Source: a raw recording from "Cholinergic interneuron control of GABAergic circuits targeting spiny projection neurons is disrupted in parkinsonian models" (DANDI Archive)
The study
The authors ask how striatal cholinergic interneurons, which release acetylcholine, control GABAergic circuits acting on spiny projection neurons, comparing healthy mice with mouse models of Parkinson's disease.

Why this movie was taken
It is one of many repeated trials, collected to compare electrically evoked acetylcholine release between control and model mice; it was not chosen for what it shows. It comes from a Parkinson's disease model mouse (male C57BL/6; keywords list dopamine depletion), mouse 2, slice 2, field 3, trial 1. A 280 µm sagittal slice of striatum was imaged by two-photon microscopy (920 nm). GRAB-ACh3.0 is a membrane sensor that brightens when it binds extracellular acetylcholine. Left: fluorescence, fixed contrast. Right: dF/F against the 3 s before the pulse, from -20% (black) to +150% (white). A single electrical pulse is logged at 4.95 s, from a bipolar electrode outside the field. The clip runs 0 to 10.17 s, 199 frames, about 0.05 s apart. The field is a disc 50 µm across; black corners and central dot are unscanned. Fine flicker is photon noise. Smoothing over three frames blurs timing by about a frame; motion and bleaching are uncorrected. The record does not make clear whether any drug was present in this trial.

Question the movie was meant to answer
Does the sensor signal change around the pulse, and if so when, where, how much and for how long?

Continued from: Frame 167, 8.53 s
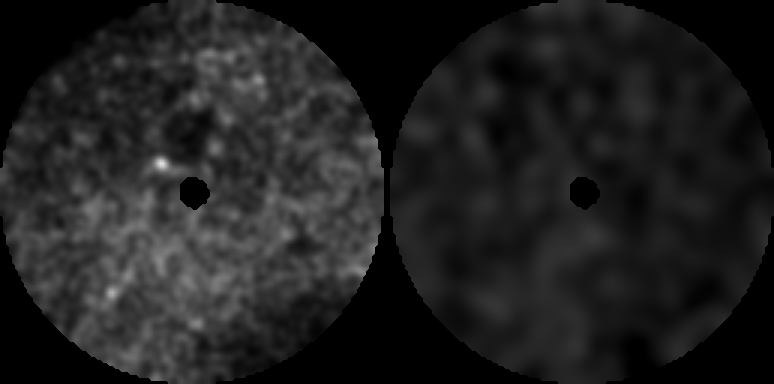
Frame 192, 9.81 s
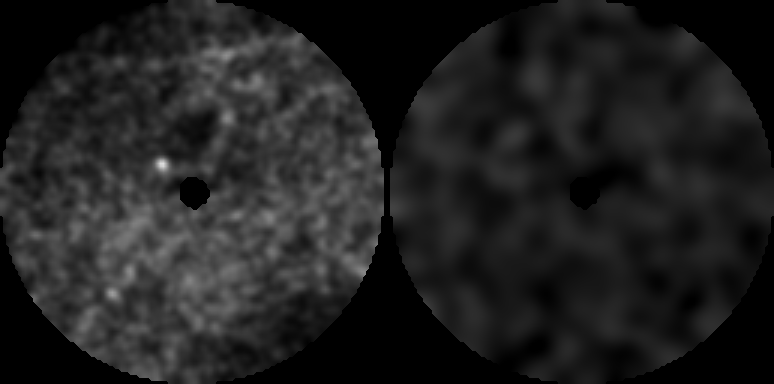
The striatal neuropil remains at rest to 9.81 s, almost 5 s after the pulse. GRAB-ACh3.0 dF/F stays within a few percent of zero across the tissue, and brief patches of about 15-25%, such as those near the rim at 9.14 s and beyond the gap at 9.40 s, are gone by the next sample, so they are probably noise rather than local release. Patches this strong occur in nearly every resting frame. The field average has sunk to about -3%, still on the slow pre-pulse trend that bleaching would give.

This long flat period indicates one transient burst: a near-synchronous rise to roughly 100% within about 0.1 s, then recovery over about a second. Dopamine-depleted tissue, if this slice was depleted, can therefore still release acetylcholine strongly and clear it without a visible lasting rise. Whether that release or clearance is altered needs many control slices: another field from this same mouse peaks at only about half this level. Absolute acetylcholine tone remains hidden by the baseline normalisation.

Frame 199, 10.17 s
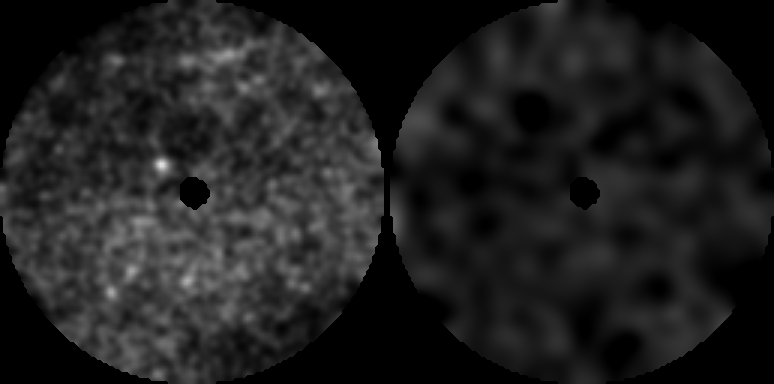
The striatal neuropil ends the trial at rest, with no further acetylcholine release resolved between 9.81 and 10.17 s, about 5.2 s after the pulse. GRAB-ACh3.0 dF/F averages about -3%, as expected if the slow decline seen since before the pulse simply continued. A patch of about 25-30% near the rim at 9.91-9.96 s is gone by 10.07 s, and since smoothed neighbouring frames share data, its brief persistence does not establish release from an axon.

A dark spot in the dim neuropil near the gap deepens from 10.12 to 10.17 s. It is only a few micrometres wide, lies where little sensor signal is collected, and appears as the whole field grows grainier, probably because smoothing has fewer frames to average at the clip's end. Noise is therefore likelier than a local fall in acetylcholine.

The cholinergic axons thus gave one resolved, field-wide burst, and the sensor recovered without a visible rebound or any lasting offset beyond probable bleaching. Whether the axons could repeat that release remains untested here.

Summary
Striatal cholinergic axons form a dense mesh that releases acetylcholine into the neuropil, where acetylcholinesterase and diffusion remove it. Until 4.83 s, GRAB-ACh3.0 showed no release event above noise. Signal appeared from 4.88 s, which smoothing explains, and plateaued at roughly 90-115% dF/F in the central neuropil at 4.98-5.03 s, with the rim peaking about a frame later because of scan order. The pulse probably made many local axons fire almost together, so no single source stood out. The signal was falling by 5.08 s in the centre and 5.14 s across the whole field. It then roughly halved every 0.2 s (time constant about 0.29 s), to about 8-18% by 5.65 s and within a few percent of zero by 6.16 s. Transmitter removal and sensor unbinding probably both shape this decay, so free acetylcholine may have vanished sooner. No rebound, second wave or lasting offset followed through 10.17 s, apart from a slow loss of under 1% per second that ran alike before and after the pulse and is probably bleaching.

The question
Yes: the signal changes clearly around the pulse. It rises across the sensor-rich neuropil to roughly 100%, peaks within about 0.1 s, halves about 0.2 s after its plateau and recovers in about 1 s. Frames at 4.88-5.03 s show the rise, 5.08-5.65 s the fall and 6.16 s onward the return to baseline. The gap and the large sensor-poor region respond weakly. Without the smoothing, the first response falls in the frame that contains the pulse, in the central part only. Control and model fields share this centre-first pattern, so it comes from the scan and not from spread. A sideways tissue shift of about 0.2 µm at the pulse, relaxing over seconds, is too small to explain the response. One trial cannot show a disease effect: peak field averages in five trials range from about 34 to 134%, and two fields of this mouse differ twofold.

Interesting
1. The fall follows a nearly constant rate, halving about every 0.2 s. Four of five trials decay with time constants near 0.3 s, but one control trial takes only 0.19 s with the same sensor. If conditions matched, sensor unbinding alone does not set the slower decay, and acetylcholine removal contributes. An acetylcholinesterase inhibitor prolongs this sensor's signal in healthy slices (PMC13449880). Moderate confidence. Test by partly blocking acetylcholinesterase here and by measuring sensor off-rate with brief acetylcholine puffs.

2. No dip beyond the slow bleaching trend follows the burst. Resting tone may be too low for the sensor to report a pause, or firing may not have paused. The flat signal is fairly secure; its cause is not. Test by recording interneuron spikes during imaging, and by adding a muscarinic antagonist to measure the sensor's unbound baseline.

3. A patch beside the rounded gap peaked at about 150% and stayed roughly 1.3 to 1.7 times the field average until about 5.4 s. Neuropil that responded strongly at the peak also stayed brighter late in the decay, so uneven response size is real in this trial and not photon noise. It decays with its surroundings, so it was larger rather than longer. It could be denser release sites or more responsive sensor membrane; which one is open. Test by averaging motion-corrected repeats of this field, then applying saturating acetylcholine to map sensor response and staining for cholinergic varicosities.

